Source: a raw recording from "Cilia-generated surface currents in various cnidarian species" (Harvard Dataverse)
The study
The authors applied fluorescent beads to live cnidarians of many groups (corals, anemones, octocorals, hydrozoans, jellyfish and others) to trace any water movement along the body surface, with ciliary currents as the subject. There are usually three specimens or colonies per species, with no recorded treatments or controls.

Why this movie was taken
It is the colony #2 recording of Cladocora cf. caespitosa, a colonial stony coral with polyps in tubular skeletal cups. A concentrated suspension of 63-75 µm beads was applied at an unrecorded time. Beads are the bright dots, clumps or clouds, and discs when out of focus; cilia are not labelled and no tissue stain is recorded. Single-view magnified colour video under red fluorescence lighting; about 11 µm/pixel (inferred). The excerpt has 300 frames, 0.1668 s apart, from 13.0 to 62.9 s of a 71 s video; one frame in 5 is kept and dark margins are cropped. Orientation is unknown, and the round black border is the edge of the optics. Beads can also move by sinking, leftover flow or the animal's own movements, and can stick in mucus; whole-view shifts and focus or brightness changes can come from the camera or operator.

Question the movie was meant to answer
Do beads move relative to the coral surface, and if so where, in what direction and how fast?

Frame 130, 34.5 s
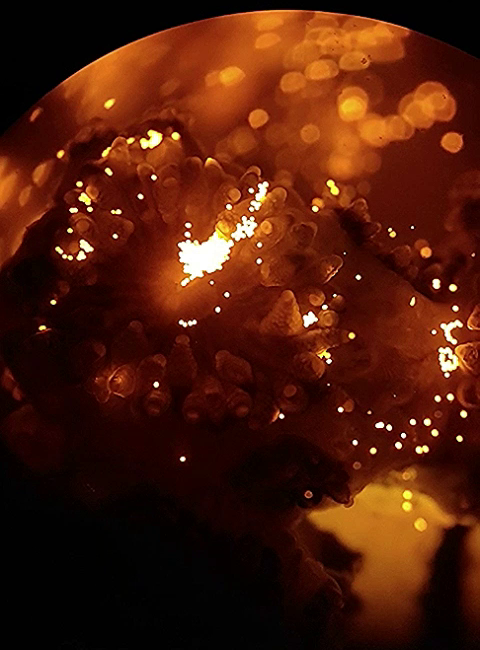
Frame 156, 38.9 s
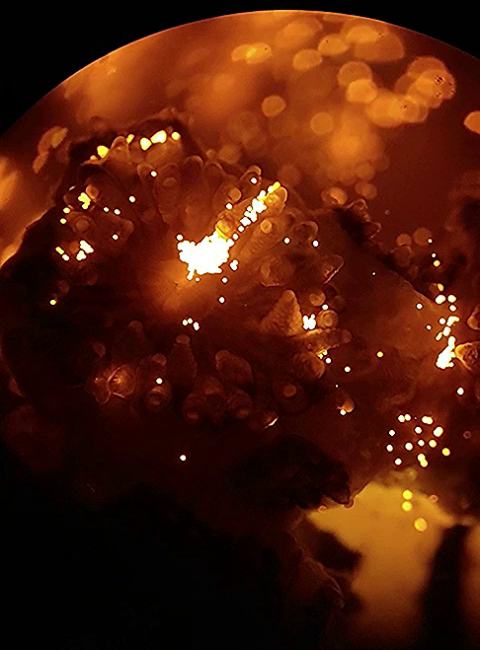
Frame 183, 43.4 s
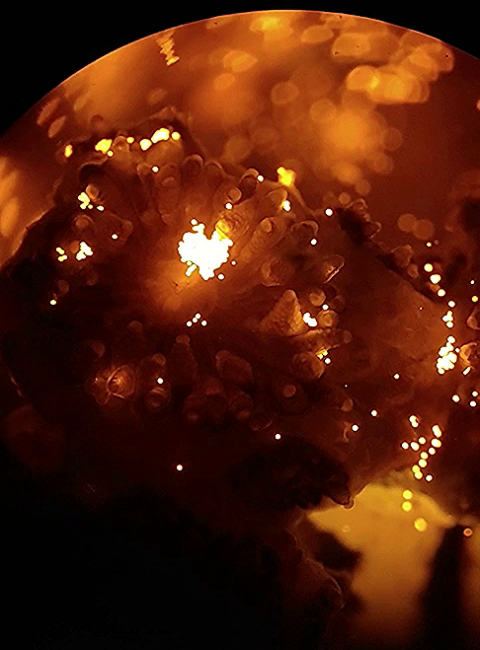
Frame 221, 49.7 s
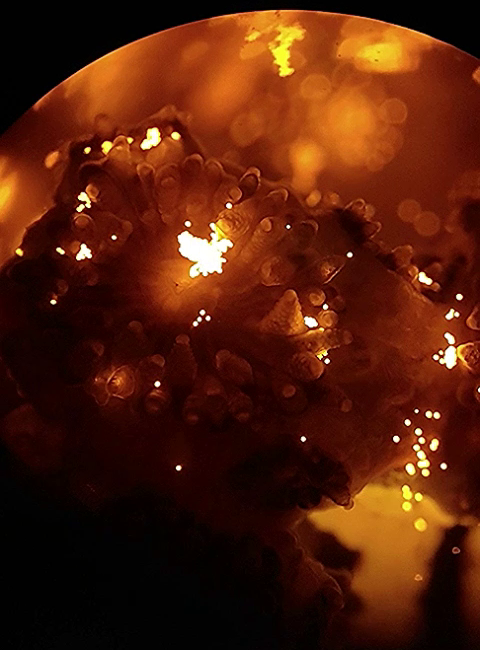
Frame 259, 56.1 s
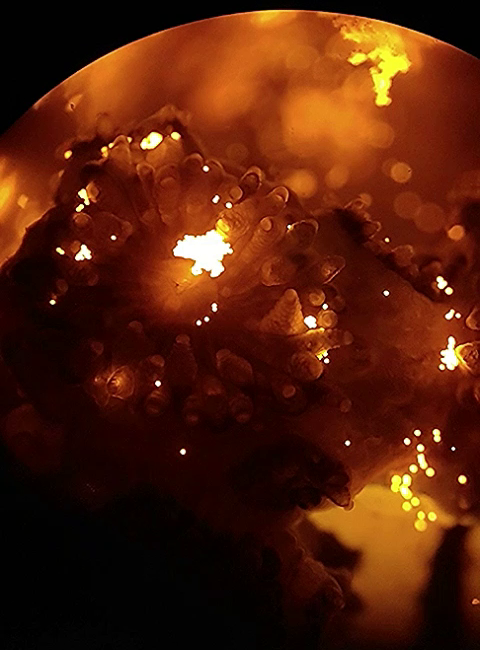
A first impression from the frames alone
Much smaller particles move outward at about the same speed as beads, which argues against sinking as the main drive on this flank. Seen: a faint speck, roughly half a bead's apparent width, crosses the flank from about 32-33 s to 43.4 s. It moves at roughly 0.1-0.15 mm/s by the inferred scale. A full-size bead follows a similar path from about 48.5 to 57.1 s, first near 0.1 and then about 0.2 mm/s. Established: for equal density, settling speed rises with the square of diameter, so a particle half as wide should sink about four times slower. Inference: similar speeds along one route favour carriage by water over sinking. This partly addresses the ambiguity the summary left open, using an internal size contrast in the same recording. The speck may be natural detritus, a small bead or a bead fragment, so its density is unknown.

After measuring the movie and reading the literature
One tiny speck drifts nearly like big beads
On one side of a coral polyp, one speck less than half as wide as the tracer beads took their route at about 0.7 times their speed, faster than expected if both were sinking and equally dense, so moving water probably carries most of them, though what drives that water is untested.

What was not tested comes first. Nothing here separates ciliary flow from other water motion: no arrested-cilia or dead-coral recording was found, the speck's density is unknown, and the other two colonies gave no usable size test.

A stony coral polyp was dusted with 63-75 um beads. These are slightly heavy, so beads crossing its flank might be sinking rather than carried. The first reader saw a smaller speck take the same route at similar speed.

The speck is real. It lingers by the crown, then crosses the flank at 105 um/s on average, peaking near 156, and stays visible to frame 208. It is about 2 pixels wide, sharp and steady, against about 5 for flat-topped beads. My first report counted a second speck; that was a linking error, the same speck followed by two tracks. The size argument on this flank therefore rests on one particle.

At matched positions the speck's speed was 0.72 of bead speed (median). It was above 0.26, the most that equal-density sinking would give, against 17 of 19 beads, and below it against 2. It was slower than 17 of 19 beads, so 'about the same speed' is loose, and about a third of bead motion could still be sinking (inference). Matched beads were typically 16 s apart from it in time. Of four specks elsewhere on the polyp, three gave 1.2-1.7 but against only two beads each, and one gave 0.21, which fits sinking-like scaling or contact with tissue.

A second argument does not need the speck. The authors prepared beads to sediment below 167 um/s. On this flank 14 of 29 bead tracks stayed faster than that, or 8 of 29 if the camera ran at the paper's 24 frames per second. The other tracks do not exceed what sinking allows. Single-view projection hides height and slope and could alter the ratio.

I therefore think water carriage is the main drive here (about 70%), while its source is open: 9 of 12 tracks beyond the polyp's edge move in the same direction, so regional or leftover flow is a live rival to cilia.

The source paper (PMC13111671) already reports strong surface currents in this coral and near-neutral beads. What is left as new is a one-speck internal check. The outward direction on this flank contrasts with the Fig. 7 legend's emphasis on flow towards the mouth, although the text allows both.

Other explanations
1. Sinking down-slope as main drive, about 15%. For: bead density, calculated 156 um/s near many bead speeds, 28 of 29 flank bead tracks outward, 439's low ratio. Against: speck ratio in 17 of 19 pairs, 14 of 29 beads above the ceiling, spread of speeds.
2. The speck is a dense grain whose sinking happens to match, about 12%. For: density unknown and only one speck. Against: needs about 0.2-0.45 g/cm3 excess density (calculated); it is bead-bright in all channels.
3. Dimmed or deeper full bead, about 3%. Against: sharp 2 px profile, while a dim defocused bead (track 244) is wide.
4. Bulk, leftover or convective flow rather than cilia, about 35% as main driver of the water (overlaps the best explanation). For: 9 of 12 off-polyp tracks go the same way. Against: fast transport recurs to about 57 s, tracks bend and accelerate over tissue, authors filmed after water settled.

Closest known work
Nearest, opened: PMC13111671, the source paper: same species and recordings, same general conclusion (surface currents carry beads). Left as new: only a one-speck internal size check of that conclusion. PMC13319206 (opened, passages): black corals, cilia-driven near-surface flow averaging 271-341 um/s using near-neutral 2-3 um algae; similar speeds, different taxon, avoids settling by tracer choice. PMC7200650 (abstract only): Porites ciliary vortices with natural and arrested cilia, the control missing here. PMC8795188 (abstract only): sediment and microplastic shedding, not speed against size. Bouderlique et al. (the paper's ref. 10) not found in the open search.

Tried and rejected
Track 457 as a second speck: rejected, a linking error; the pooled small-track figures of a check (38 pairs, median 0.76; 7 pairs within 60 frames, median 0.93) include it and are not relied on. First detection script gave no output, replaced in a check. Tentacle patches failed for registration at early frames; substrate patch used. 1-3 px detections with peak about 50 excluded as texture. Top clump centroid too jumpy to use as a flow measure. Cross-colony size test failed for lack of matched specks. Dimmed-bead explanation rejected from profiles.
Could processing create the result? Keeping one frame in 5 leaves steps under 6 px, and the speck is visible in each frame viewed; ratios do not depend on scale or frame rate, absolute speeds do (0.8x at 24 frames/s). Single-view projection hides height and slope: it could hide vertical sinking and mix particles at different heights, so it can alter the ratio. The excerpt starts at 13 s, so bead application is not seen.

